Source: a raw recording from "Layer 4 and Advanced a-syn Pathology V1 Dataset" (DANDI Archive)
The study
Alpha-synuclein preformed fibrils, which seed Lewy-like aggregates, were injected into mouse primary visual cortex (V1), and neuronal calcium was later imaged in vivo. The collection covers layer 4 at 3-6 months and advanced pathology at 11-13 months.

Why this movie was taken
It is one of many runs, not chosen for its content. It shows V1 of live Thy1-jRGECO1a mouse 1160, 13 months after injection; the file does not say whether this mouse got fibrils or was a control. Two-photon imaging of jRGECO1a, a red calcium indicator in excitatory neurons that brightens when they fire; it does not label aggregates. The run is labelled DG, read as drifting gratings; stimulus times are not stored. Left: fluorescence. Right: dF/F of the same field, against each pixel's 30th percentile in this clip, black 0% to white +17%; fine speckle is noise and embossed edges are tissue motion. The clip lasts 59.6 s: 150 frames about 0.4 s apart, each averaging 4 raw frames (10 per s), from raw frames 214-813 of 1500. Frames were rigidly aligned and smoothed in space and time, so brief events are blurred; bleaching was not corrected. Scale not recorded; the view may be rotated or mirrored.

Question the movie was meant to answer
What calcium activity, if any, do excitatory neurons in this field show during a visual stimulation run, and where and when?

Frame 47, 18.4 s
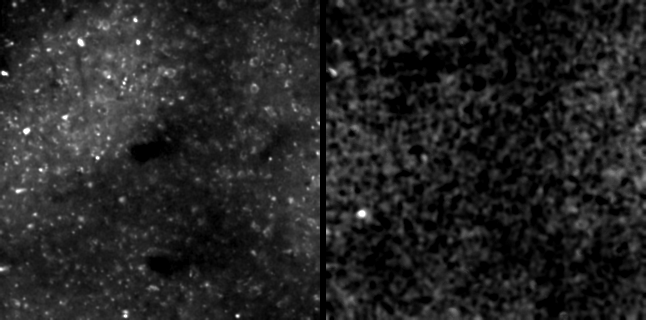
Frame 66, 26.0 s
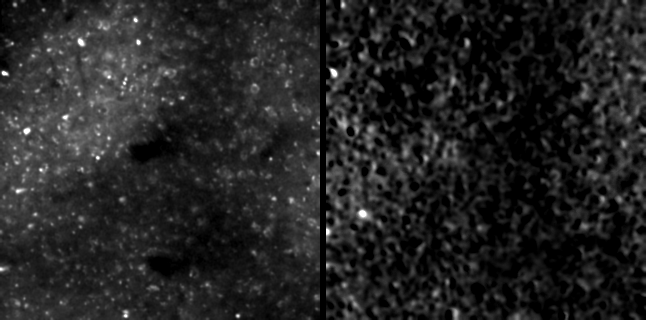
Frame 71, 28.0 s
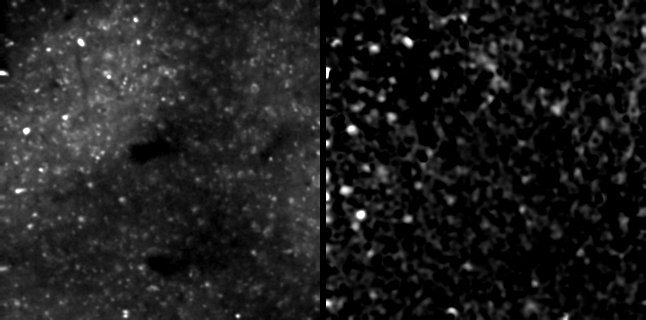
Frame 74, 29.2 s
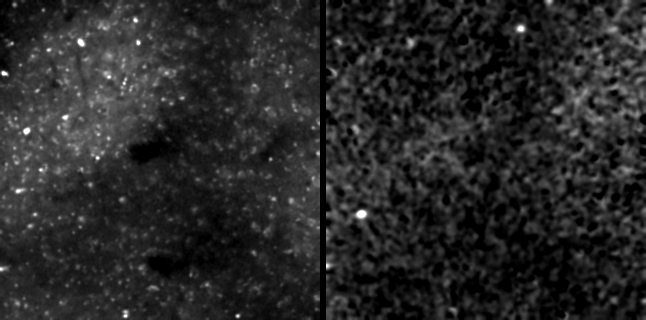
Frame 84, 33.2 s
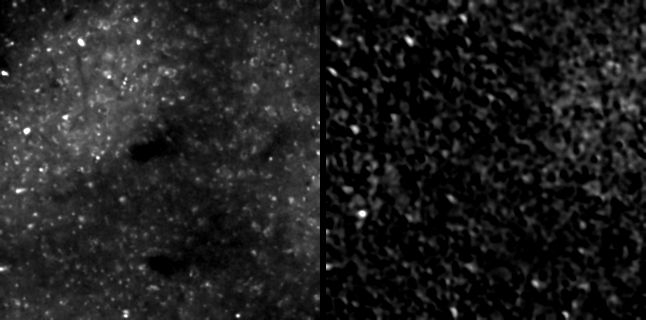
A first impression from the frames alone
A sub-somatic body climbs over seconds, holds a plateau for over 10 s, then declines slowly. Seen: the body is faint until 13.2 s, climbs over seconds, reaches about 4.5 times its resting contrast, and is still about twice resting at 59.6 s. It appears as a dark spot in the early dF/F frames (0-10 s) because its baseline comes from its own raised state, which supports a real change of level. It kept its contrast through the depth shift at 28.0 s, when its neighbours lost about a quarter of theirs. Known: jRGECO1a fades within about a second after brief firing, and calcium-free jRGECO1a brightens as pH rises. Inference: either an isolated varicosity or spine with failed calcium clearance, or an indicator-filled organelle losing its acidity. The second would make the event organelle failure rather than signalling, and neither is described in the background.

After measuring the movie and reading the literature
A small neuronal spot stays bright for 45 seconds
In one movie of a living mouse's visual cortex, one spot about a third as wide as a nerve cell body brightened almost fourfold within a few seconds and was still about twice as bright 45 seconds later while its neighbours barely changed; the movie cannot tell whether the cause was calcium, acidity in an organelle or something else.

First, what is missing. The claim of cause needs a z-stack, the unsmoothed full run and a calcium-insensitive pH control. None can be run here, so mechanism is untested.

What is seen. One of 536 bodies in this V1 movie is dim but present for 13 s, brightens within about 3 s, holds 3.4-4.0 times its resting contrast from about 17 to 31 s, and falls slowly to about twice rest at 59.6 s. The rise is in raw fluorescence, unclipped, 70 times the block noise and six times the next largest step. The other 381 measured bodies stay within a few percent in the median, and field similarity is flat at onset. Width is nearly constant, and at most about 0.2 px of its drift is its own. When the tissue shifts at 28.0 s, neighbours dim to 0.82 and it does not.

Processing. Averaging four raw frames and 1-2-1 smoothing spread an ideal step over about two frames, so they blur the start but cannot make a 45 s elevation. The excerpt hides what came before and after: the true end and any repeat are unknown. The dF/F baseline explains only the early dark spot.

What it may be. It has the median width of the field's bodies and about a third of a soma's outer diameter, roughly 3-4 um if somata are 10-12 um. That is large for a spine or one lysosome, so 'varicosity or spine' is only partly plausible. No process lights with it.

Repetition. No other sub-somatic step appears in five other movies, although 19-20 of 20 synthetic copies are recovered; quarter-size ones are missed. One soma-sized structure in mouse 1222 steps up for the last 8 s. Elevations of about 10-15 s that end occur in wider structures in rec_16238479 (same mouse) and rec_16238633, with brief transients on or after them. So prolonged elevation is not special to small bodies, which modestly favours calcium. Against calcium, this body shows no brief transients and outlasts all those cases, while normal half-decay is 0.11-0.18 s.

Known background. Nearest is PMC5686812: dendritic transients over 8 s, in wild type too. jRGECO1a gathers in lysosomes but is called non-responsive there. The accessible record does not report this event, and no source paper was found.

Judgement. Real, isolated, n = 1. Prolonged local calcium about 45%, lysosomal change about 25%, soma pole 15%, arriving object 10%. Nothing ties it to synuclein, because the mouse's treatment is unknown.

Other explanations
1. pH or calcium change in an indicator-filled lysosome cluster, about 25%. For: jRGECO1a accumulates in LAMP-1 puncta and in Thy1-jRGECO1a mice; compact, isolated, no brief transients, single rise and slow fall. Against: puncta are described as bright and non-responsive; this spot was dim at rest; about 3-4 um is large for one lysosome. No pH measurement. 2. Pole of a soma with sustained cellular calcium, about 15%. For: wider structures show sustained steps. Against: no larger outline. 3. A bright object arriving in the plane, about 10%. Field-wide depth change is excluded (381 statics and field similarity flat at onset); a single object landing within about 0.2 px of the existing body is unlikely, but only a z-stack excludes it. 4. Photoswitching or unknown, about 5%: known under blue light, no neighbour switches. 5. Bleaching, dF/F baseline, clipping, averaging, splice or motion embossing cannot make the rise; statics lose only about 5%, so ordinary bleaching does not explain the fall, though faster local bleaching of the bright state is untested.

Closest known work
Nearest: PMC5686812 (opened): dendritic calcium transients longer than 8 s in motor cortex, commoner in APP/PS1 but present in wild type. Same: prolonged sub-somatic rise in vivo. Differs: amyloid model, running mice, dendrites seen lengthwise. Left as new: one isolated compact spot staying up more than 45 s at 13 months in a synuclein study. PMC4846379 (opened): jRGECO1a in LAMP-1 puncta, bright, non-responsive; blue-light photoswitching; no spontaneous slow step in passages read. PMC6181368 (opened): Thy1-jRGECO1a half-decay 110-180 ms, lysosomal accumulation; no slow events in passages read. PMC12103342 (opened): dystrophic neurites with raised resting calcium in 5XFAD slices, static comparison; it cites Kuchibhotla 2008, not opened. PMC8643497 (opened): striatal fibrils, S1 hyperreactivity; mentions earlier slower calcium decay in a synuclein transgenic. PMC6664352 (opened): dendritic plateaus, none of tens of seconds in passages read. PMC7328672 (opened): mitochondrial calcium overload before neuron death.

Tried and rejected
Field drift, focus, bleaching, clipping and dF/F scaling as source of the rise. A connected process lighting with it: none. Matching the body in the mouse's other runs: failed. Slow trends in rec_16238661: below the step criterion. Candidate x20 y228 in rec_16238633: a soma flashing briefly. Spot x137 y20 at 29-30 s here: an already bright body changing about 20% around tissue motion. Downward-step mirror test: this movie's largest is 6.9 noise units against 34.1 upward, so the event is not a symmetric fluctuation; but other movies reach 8.6-15.8 downward in wider, active structures. Three searches refused.

